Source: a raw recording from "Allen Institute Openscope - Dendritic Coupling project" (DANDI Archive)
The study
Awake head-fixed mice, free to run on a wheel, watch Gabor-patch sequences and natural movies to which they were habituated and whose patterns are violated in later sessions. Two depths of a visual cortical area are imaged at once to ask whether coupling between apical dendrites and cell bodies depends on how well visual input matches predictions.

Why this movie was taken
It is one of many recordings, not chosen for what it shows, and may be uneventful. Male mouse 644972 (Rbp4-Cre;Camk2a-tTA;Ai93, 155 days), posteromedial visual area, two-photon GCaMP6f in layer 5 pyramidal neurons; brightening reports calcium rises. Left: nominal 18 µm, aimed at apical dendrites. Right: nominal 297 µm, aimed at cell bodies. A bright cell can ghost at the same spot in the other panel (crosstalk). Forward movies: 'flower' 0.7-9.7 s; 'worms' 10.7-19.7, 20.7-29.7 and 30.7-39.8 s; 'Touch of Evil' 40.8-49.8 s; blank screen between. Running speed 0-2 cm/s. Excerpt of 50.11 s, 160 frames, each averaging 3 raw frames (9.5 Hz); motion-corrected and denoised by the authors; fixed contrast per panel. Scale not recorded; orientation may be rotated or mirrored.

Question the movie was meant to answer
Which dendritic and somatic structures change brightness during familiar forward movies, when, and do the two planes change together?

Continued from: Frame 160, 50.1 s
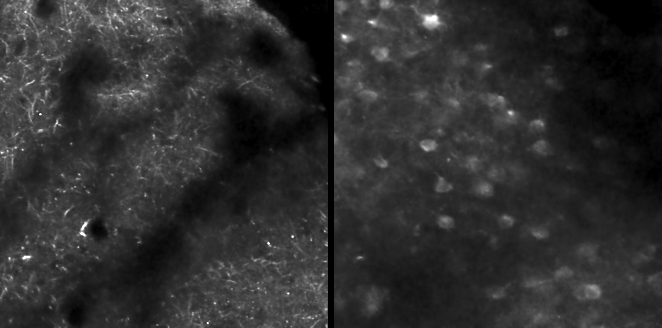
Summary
Layer 5 pyramidal cell bodies fire spikes, and their apical dendrites reach superficial cortex. From other work, back-propagating spikes or dendritic calcium spikes can carry calcium into the tuft. In this movie small, changing sets of neurons took turns being active against steady ring-shaped somata. Joint rises of somata and tuft branches occurred throughout, including at 2.5, 4.4, 9.5-9.8, 11.7, 13.2, 17.0-17.3, 18.6, 19.5, 20.2, 25.2, 27.7, 28.7, 33.4, 35.0, 36.9, 38.1, 40.0, 41.6 and 43.8 s, mostly lasting under about a second in the tuft. Several cells saturated with thin dendrites visible, probably during spike bursts. Quieter periods fell around 15-17 s, early in the second 'worms' showing (about 21.6-24.6 s) and around the change to 'Touch of Evil'. Some somata rose without an evident tuft partner, as at 25.5, 32.1 and 39.1 s. Activity occurred in movies and in blank gaps, and no movie onset or offset reliably produced a population rise.

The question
The movie answers this partly. Tuft branches, forks and puncta changed in the superficial plane; somata, some proximal dendrites and a punctum changed in the deep plane. The planes often changed together, and specific pairs recurred: the lower-corner soma with a nearly straight branch (18.6, 28.7, 35.0 s), a diffuse mid-field cell with the long straight branch (2.5, 9.8, 11.7, 19.9 s), the compact soma with the mid-top cluster (13.2, 27.7, 38.1, 43.8 s), and a bursting soma with a top branch (11.7, 36.9 s). Among events matched by time, four soma-branch pairs shared three or more, whereas shifting one plane in time never gave more than one such pair, so the co-timing is not chance. Very bright somata can leave ghosts at their own spot, but the paired branches lie elsewhere. No branch was traced to a soma, so a shared input is not excluded. With only familiar movies and few repeats, neither visual drive nor dependence on prediction can be judged.

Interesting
1. Soma-branch pairs persisted across days. In a recording of the same field one day earlier, the bursting soma and top branch, and the compact soma and mid-top cluster, were again active together; a week later the diffuse mid-field cell rose with its mid-field segment. This favours branches of one neuron, with moderate confidence because the planes differ by a few micrometres. Sparse labelling with volumetric imaging would settle it.

2. Tuft calcium fell before somatic calcium in 28 of 30 paired events, by about 0.3 s, including 17 of 19 with an unclipped soma. The pattern is fairly certain; the cause, faster dendritic clearance or longer somatic firing, is not. Slower somatic kinetics are known in V1 [PMC6974354]. Somatic electrophysiology would test it.

3. Coupling looks asymmetric. The compact soma brightened at 17.3, 25.2 and 30.9 s with its mid-top cluster silent or weak, although the cluster's four strong rises all came with that soma. In V1, about 40% of somatic events fail to reach the distal tuft while nearly all tuft events appear in the soma [PMC6974354]. Confidence is moderate, because one plane samples little of a tuft. Inhibiting tuft-targeting interneurons in traced cells would test what sets the invasion.

4. 'Worms' evoked no consistent sequence: about 2.9 s in, the first showing was active and the second quiet, while the third was active nearby in largely different neurons. Deep activity was higher in the few periods with slight running (around 12.5-15, 32.5-35 and 37.5-40 s), so arousal may matter, but five such bins are too few to be sure. Many repeats with pupil and running records would help.

